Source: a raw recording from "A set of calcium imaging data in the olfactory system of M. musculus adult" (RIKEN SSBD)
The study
Two-photon GCaMP imaging in living adult mice of olfactory sensory neurons (OSNs) and of mitral/tufted cell dendrites in the olfactory bulb, under controlled nasal airflow and odor presentation. Series vary airflow rate, odor, dilution, and periodic versus continuous flow.

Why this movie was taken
It is one trial of many in a series on mechanosensory (airflow) responses, not chosen for what it shows. It films OSN cell bodies in the olfactory epithelium (site inferred from a folder name); GCaMP variant not recorded. Artificial sniffing, one cycle per 0.6 s (inferred), then probably an odor of unknown identity. Stimulus times are not recorded; odor onset near 49 s is inferred from sampled trials. Both panels show the same 509 x 24 µm strip, 0.66 µm per pixel. Top, gray: fluorescence, lightly smoothed. Bottom: dF/F against the mean of 42-47 s, 3 µm blur: black no change, red +18%, yellow +48%, white +90% or more (clipped), blue -15%, cyan -30%. 282 frames, 0.106 s apart, each the mean of 3 scans, cover 30.0 to 59.8 s of a 60 s recording. No motion or bleaching correction; airflow may move the tissue.

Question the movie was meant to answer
Does calcium in OSN cell bodies change during artificial sniffing and the probable odor, and if so when and in which parts of the strip?

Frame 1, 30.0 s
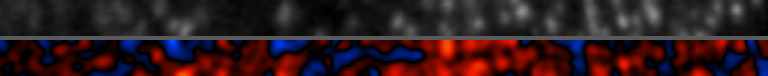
The strip is a sheet of olfactory sensory neurons, whose GCaMP-filled cell bodies appear as small bright spots several micrometres across, denser and brighter toward one end. That unevenness may reflect expression, resting calcium or depth in the focal plane. From other work, each mature neuron typically expresses one odorant receptor and sends cilia into the nasal mucus. Receptor binding raises cAMP through Golf and adenylyl cyclase III, opening CNG channels; calcium entry then opens chloride channels, and the depolarization drives spikes and further calcium entry at the soma. Many of these neurons also respond to airflow pressure, apparently through the same cAMP cascade. The experiment asks whether artificial sniffing alone moves somatic calcium, and whether the probable odor later recruits a subset matching its receptors.

At 30.0 s the neurons show no strong, cell-restricted calcium rise. The dF/F map is a patchwork of small increases and decreases, with a modestly elevated cluster near mid-strip where several cell bodies lie. Because the reference is 42-47 s, elevation means only that these cells are brighter now than later: slightly higher calcium, bleaching, noise or tissue shift could each explain it. One frame cannot show whether calcium follows the sniff cycle.

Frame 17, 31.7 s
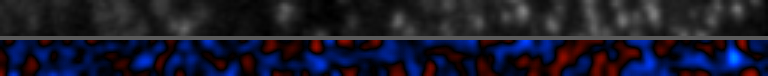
The olfactory sensory neurons and the dim tissue between them brighten and dim together about once per inferred sniff, without a sustained somatic calcium rise. Across the strip the typical change is only 2-3% either way, with highs near 30.0, 30.6 and 31.3 s and lows between them. The mid-strip cluster rides the same rhythm: it falls from about 12% to near reference within half a second, rebounds to about 9% at 30.6 s, and is back near reference by 31.7 s. Slow bleaching cannot produce a fall and rebound that quick, so of the earlier explanations it now looks weakest.

Highs about 0.6 s apart fit the inferred sniff, though three cycles are few. Airflow could lift the epithelium slightly through the focal plane, changing unrelated cells and background together. A weak, shared mechanosensory calcium signal would look similar, because many neurons respond to pressure; so small a fluctuation does not separate the two.

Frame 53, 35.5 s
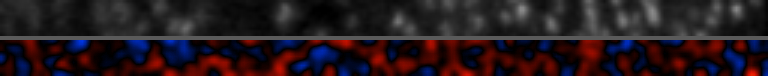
The olfactory sensory neurons keep following the inferred sniff, and their average calcium signal does not change. Between 31.8 and 35.5 s the strip passes through seven highs about 0.6 s apart, each swinging roughly 2.5% about a level flat to within 1%. A high typically arrives within 0.1-0.2 s and fades over 0.3-0.4 s. Somata swing more than the dim tissue between them; the crowded neurons and one elongated cell profile toward the brighter end reach about 10% at the highs. No cell shows a rise of its own.

A small pressure-driven calcium pulse with each sniff would produce this quick rise and slower fade, since cAMP signalling would engage many neurons at once. Sideways movement is a poor explanation: the sniff-linked displacement is only about 0.1 µm or less, and the two flanks of the bright soma near the crowded end rise and fall together. A slight change in depth remains possible, because it could brighten somata and background without moving them sideways.

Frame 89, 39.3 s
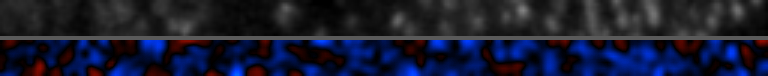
The olfactory sensory neurons continue the same sniff-linked fluctuation, and no soma shows a calcium response of its own. From 35.6 to 39.3 s the strip passes through six highs about 0.6 s apart, with the sniff-averaged level steady at less than 1% below reference. The low at 39.3 s is one trough: the strip was about 3% above reference at 39.0 s and is about 3% below it 0.3 s later, with local decreases to about 10%. A bleaching trend or a gradual loss of calcium cannot explain so brief a change.

The steady average matters biologically: if each sniff does admit a little calcium, the neurons clear it before the next, so nothing accumulates over six cycles. The alternative is that airflow shifts the epithelium slightly in depth and back each time. The dim background joins in, which fits movement but also fits out-of-focus neurons lying between the sharp ones.

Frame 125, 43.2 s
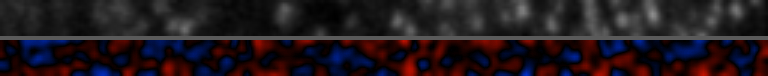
The olfactory sensory neurons show six to seven more cycles of the same fluctuation, again without any one soma breaking away. Highs come at about 0.6 s spacing through 43.2 s and the lows, including 41.9 s, fall between them; the sniff-averaged level rises by only about 1%. The somata keep their places and relative brightness.

Unchanged swings over more than twenty inferred sniffs argue against build-up of calcium, and equally against fading of a pressure response. Repeated puffs do drive firing in mouse olfactory neurons in other work [PMC7198493], so a small pulse per sniff is plausible here. The last moments lie inside the 42-47 s reference window, so they show departure from an average that itself contains sniffing. Whether pressure-driven calcium entry or slight depth movement produces the fluctuation remains unresolved.

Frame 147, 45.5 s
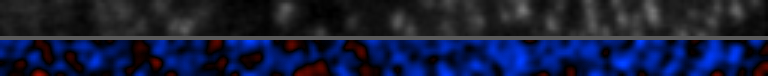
The olfactory sensory neurons fluctuate together, rapidly and reversibly, with no calcium build-up. Somata and the dim tissue between them peak at about 43.3, 43.8, 44.4 and 45.1 s and dip between, once per inferred 0.6 s sniff. The deepest dip, at 45.5 s, takes the strip from about 2% above reference to 4-5% below it over 0.4 s, and the crowded region to about 6% below. No subset of neurons stands out, as expected before the probable odor.

The speed of the fall does not by itself rule out calcium. In awake mice, some olfactory sensory neuron somata follow individual breaths even with the slow indicator GCaMP3 [PMC9354957], so a partial decay within one sniff is possible. What favours depth movement is that nearly all the tissue, bright or dim, falls at the same moment. What favours calcium is the quick rise and slower fade. The two could coexist.

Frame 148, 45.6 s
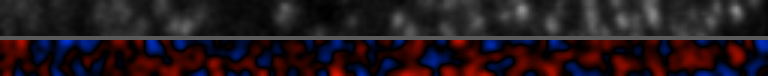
The olfactory sensory neurons and the dim tissue between them rebound together within one frame, about 0.1 s, from 4-5% below reference to 1-2% above it. The crowded region, which had dipped most, recovers too. Somata brighten in place and no cell stands out.

This is the steep upstroke that opens each cycle. Its regularity, 0.60 s from the start, fits machine-paced airflow better than heartbeat or the animal's own breathing. Nearly all of the strip rises in phase, but not equally: the isolated soma swings only about half as much as the bright soma near the crowded end. That argues against a uniform flicker of the illumination. Neurons could differ in pressure sensitivity, which varies with the receptor expressed, or in how far they lie from the focal plane. GCaMP can brighten within 0.1 s of calcium entry, so the rise alone excludes neither.

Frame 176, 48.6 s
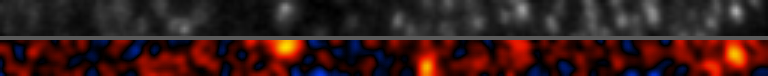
A few olfactory sensory neurons now raise calcium on their own, the first clear cell-restricted response. Through 48.0 s, somata and background only fluctuate together with the sniff. At 48.4-48.5 s an isolated soma and a spot where little resting signal is visible, probably a dim or slightly out-of-focus neuron, start to rise. One frame later, at 48.6 s, they and a bright soma near the strip's crowded end reach about 40-45% above reference. A smaller soma beside that cell and a dim spot in the sparse region begin more modestly, at about 10-20%. Many bright neighbours rise little.

The strip-wide elevation at 48.6 s is no larger than in earlier sniffs, so movement poorly explains these peaks. They rise on the upstroke of one inferred sniff, as when inhaled odor first reaches neurons with matching receptors and cAMP-driven depolarization carries calcium to the soma. The same cells rise at nearly the same time in a repeat trial of this field, which makes spontaneous firing unlikely. Onset near 48.4 s suggests the inferred 49 s is slightly late.

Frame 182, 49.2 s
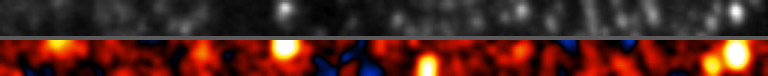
The responding olfactory sensory neurons keep accumulating calcium for a full inferred sniff cycle, so the rise is now sustained. The isolated soma, the bright one near the crowded end and the dim neuron between them climb to the map's ceiling, at least 90% above reference. The smaller soma beside the crowded-end cell, already rising at 48.6 s, reaches about 60%, and a dim spot toward the sparse end, starting only about 0.1-0.2 s later, reaches about 50%. The sparse-region spot keeps a smaller rise.

Between 48.9 and 49.1 s the surrounding tissue returns to reference while these cells stay high, which movement explains poorly. The crowded-end soma's brief sag at 48.9 s and part of the last jump probably reflect the shared fluctuation added to real calcium.

Continued receptor-driven cAMP signalling, outpacing calcium removal, probably sustains the climb. At 49.2 s the surroundings also reach about 7%, roughly twice the earlier sniff highs: many neurons may respond weakly, or out-of-focus responders may add light. Strong recruitment stays sparse, favouring odor over a general airflow response.

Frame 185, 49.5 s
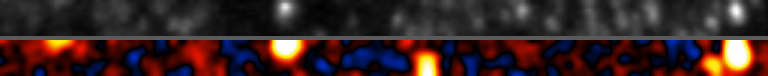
The strongly responding olfactory sensory neurons hold their calcium high while the tissue around them falls away, separating the odor-like response from the shared fluctuation. The isolated soma, the bright crowded-end soma and the dim neuron between them sit at or near the map's ceiling, and the raw fluorescence of the two brightest climbs little further after the jump at 49.2 s. The smaller crowded-end soma and the sparse-end spot hold near 50%. The sparse-region spot stays about 15-20% up, so it also counts as recruited. A moderately bright soma among the crowded neurons fades with its surroundings and stays doubtful.

The surrounding tissue slips from about 7% above reference at 49.2 s to about 1% by 49.5 s, one inferred sniff after the dip at 48.9 s.

Somatic calcium probably bridges the sniff cycle because cAMP-driven depolarization, calcium clearance and GCaMP unbinding all outlast it. The responding set remains sparse, as receptor selectivity predicts.

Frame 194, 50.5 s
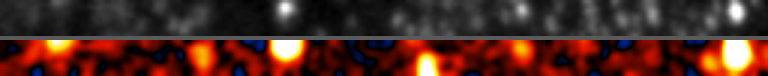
The responding olfactory sensory neurons go on gaining calcium through nearly two more inferred sniffs. The isolated soma, the bright crowded-end soma and the dim neuron between them stay at the map's ceiling, but their raw fluorescence still climbs, mostly on the sniff upstrokes near 49.8 and 50.4 s. The sparse-end spot climbs to about 75%. The smaller crowded-end soma moves the other way, from about 60% at 49.3 s to about 40%, an early sign of adaptation or waning drive in that cell.

Two weaker responders are now clear. The sparse-region spot reaches about 40% at the highs and keeps about 25% at 50.1 s; a moderately bright soma toward the crowded neurons does much the same, although it swings strongly with each sniff. Their receptors may bind the odor weakly, though partial focus could also shrink the signal.

The surrounding tissue keeps its 0.6 s rhythm on a level raised by 2-3%, so a faint, broad response or stray light from responders accompanies the sparse strong one.

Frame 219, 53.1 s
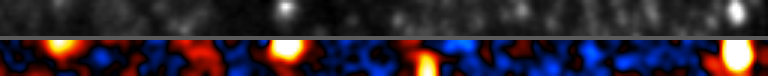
The responding olfactory sensory neurons reach their highest calcium in this interval and most then begin to decline. Behind the map's ceiling, the raw fluorescence of the isolated soma crests near 51 s and that of the bright crowded-end soma near 52 s; both slip by only a few percent of their rise by 53.1 s. The dim neuron between them and the sparse-end spot crest near 51-52 s, and the sparse-end spot has lost roughly a tenth of its rise by 53.1 s. The sparse-region spot falls by about a quarter, and the smaller crowded-end soma, which peaked earlier, keeps falling.

The weakly responding soma toward the crowded neurons shows large sniff swings, from about 40% at 52.3 s to under 10% at 53.1 s, when the crowded region around it dips by about 5% and locally by 14%. Averaged over each sniff it declines little, so shared movement or sniff-linked calcium adds to a persisting response.

Calcium-calmodulin feedback on CNG channels can cause such decline [PMC7198493], but odor may also be leaving. The raised level of the surrounding tissue fades too. No strong responder is added.

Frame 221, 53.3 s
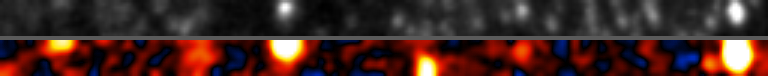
The weakly responding olfactory sensory neurons recover together with the surrounding tissue within about 0.2 s, so their calcium had not collapsed at 53.1 s. The background rises from about 3% below reference to about 3% above it. The soma toward the crowded neurons, almost lost at 53.1 s, is back near 20% by 53.2 s and 28% by 53.3 s, while the sparse-region spot and small crowded-end soma return to roughly 28-34%. A rebound this fast and widely shared is the usual sniff upstroke riding on whatever calcium the cells hold. It says nothing against the slower decline of these cells, which shows only when whole sniffs are compared: at 53.3 s they still stand below their 50.5 s highs.

The isolated soma and bright crowded-end soma remain at the map's ceiling, and the dim neuron between them dips briefly and returns to it. The sparse-end spot, about 80% at 53.1 s and 70% at 53.3 s, is below its earlier 90% peak. Sideways movement is too small to explain that easily, so its calcium is probably starting to fall. No new neuron joins.

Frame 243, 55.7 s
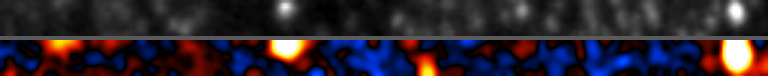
The responding olfactory sensory neurons are now losing calcium at different rates. Averaged over whole sniffs, the dim mid-strip neuron falls from about 60% to 45% and the sparse-end spot from about 55% to 40%. The sparse-region spot slips from about 20% to 14%, the small crowded-end soma from about 21% to 16%, and the soma toward the crowded neurons only slightly. The isolated soma and bright crowded-end soma stay at the map's ceiling, but their raw fluorescence also sinks, by roughly a twentieth of the rise.

The surrounding tissue still dims and recovers with each sniff and has returned to near its reference level. Movement would not make separate cells decline steadily on top of that rhythm, and bleaching would not single out responders.

Adaptation through calcium-calmodulin feedback on CNG channels would lower the drive, as would odor leaving the nose; either lets calcium removal win. The brightest cells may simply hold enough calcium, or bind the odor tightly enough, to fall more slowly.

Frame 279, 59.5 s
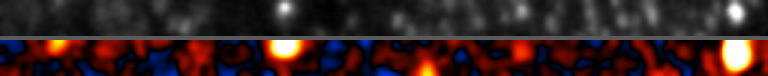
The strongest olfactory sensory neurons keep their calcium high to nearly the end of the recording, about 11 s after the rise began, while every responder goes on declining slowly. The isolated soma and bright crowded-end soma remain at the map's ceiling, yet their raw fluorescence keeps sinking. Averaged over whole sniffs, the dim neuron between them drops from about 40% to 27% and the sparse-end spot from about 40% to 30%; their brightest points still touch 45-50% in single frames. The sparse-region spot approaches its resting level, at about 6%, so partial recovery is visible. The soma toward the crowded neurons and its small crowded-end neighbour also weaken, despite rebounding with each sniff.

The surrounding tissue keeps the 0.6 s rhythm at an unchanged size and averages slightly below reference, by no more than about 1%, too little for bleaching to explain the decline.

Sparse, sustained calcium remains the clear response, probably odor-driven, now decaying through adaptation, loss of odor or both. A small airflow signal still cannot be separated from depth movement.

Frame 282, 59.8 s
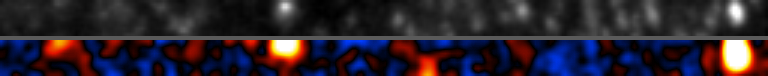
The strongest olfactory sensory neurons keep their calcium high to the last frame while the tissue around them dims once more with the sniff. The surroundings go from about 2% above reference to about 2% below it within 0.3 s. The sparse-end spot and the dim mid-strip neuron drop with them to roughly 35%, and the soma toward the crowded neurons falls from about 25% to near 10%. This last dip is part of the shared rhythm, not evidence that calcium is clearing.

The clearing shows over whole sniffs instead. Since the crest near 51-52 s the isolated soma has lost about a quarter of its raw rise, and the bright crowded-end soma about 15%, an underestimate because it was partly saturated. The sparse-end spot has lost half, the mid-strip neuron about two thirds and the sparse-region spot about four fifths.

Over the whole recording, a sparse subset responds from about 48.4 s for at least 11 s, probably through odor receptors and cAMP-driven depolarization, and is partly recovered at the end. Adaptation and departing odor remain indistinguishable without the stimulus times. Before the response, sniff-linked calcium was not separable from depth movement.

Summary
Olfactory sensory neurons turn odor binding, and in many cells airflow pressure, into cAMP. From other work, CNG channels then admit calcium, depolarization drives spikes, and somatic calcium rises, which GCaMP reports. From 30 to about 48.3 s, no neuron here broke away from its neighbours. Somata and the dim tissue between them brightened and dimmed together every 0.60 s, by 2-3% either way across the strip and more in somata, with a quick rise and slower fade. The size and timing of this rhythm never changed, and it did not build up. At 48.4-48.5 s an isolated soma and a dim mid-strip neuron raised calcium on their own; within about 0.3 s a bright and a smaller soma near the crowded end, a sparse-region spot and a sparse-end spot had joined, and a weaker soma toward the crowded neurons was clear by 49.8 s. Three cells exceeded 90% above the 42-47 s mean by 49.2 s. Most crested near 51-52 s, the smaller crowded-end soma near 49.5 s, and all then declined. Raw fluorescence, not limited by the map's ceiling, shows the isolated soma losing about a quarter of its rise by 59.8 s, the sparse-end spot half, the mid-strip neuron about two thirds and the sparse-region spot about four fifths. The surrounding tissue rose by 2-3% on average near 50 s and returned. Most neurons were never strongly recruited, and recovery is only partial.

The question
Partly. The movie clearly shows a later calcium rise in a few scattered somata, starting at 48.4-48.6 s, plain at 49.2 s and still present at 59.8 s. At 53.1 s the strong responders stay high while surrounding tissue falls, so movement cannot explain them. A repeat trial of the same field recruits the same cells at nearly the same time, so the response is stimulus-evoked rather than spontaneous. The sniff-linked fluctuation keeps its size across the onset, which favours odor over a change in airflow, though odor onset is only inferred. For sniffing alone, a fluctuation locked to the inferred sniff is certain, but its cause is unresolved. Sideways movement is too small (about 0.1 µm or less) to explain it. A small pressure-driven calcium pulse would fit its shape and its reproducible differences between cells; slight depth movement would fit its nearly uniform phase and the shared background. In other work, olfactory sensory neuron terminals in the bulb lock to sniffing without added odor [PMC7378796].

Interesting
1. Responders decline at very different rates: the smaller crowded-end soma peaks about 2 s before the others, the mid-strip neuron loses two thirds of its rise, and the isolated soma only a quarter. Receptors may differ in affinity or adaptation, or odor may be leaving; confident of the difference, not of the cause. Test with known odor on and off times and several concentrations.

2. Sniff-linked swings differ between somata, with the isolated soma swinging about half as much as the bright crowded-end soma, and the strip-wide pattern of swings repeats in a second trial. That could be differing pressure sensitivity or differing depth; unsure. A calcium-insensitive co-label, or stopping the airflow, would separate them.

3. Two strong responders, the mid-strip neuron and the sparse-end spot, were dim at rest. Low resting calcium, low GCaMP expression or partial focus could explain this; moderately sure of the dimness, unsure of the cause. Volumetric imaging with a co-label would tell.

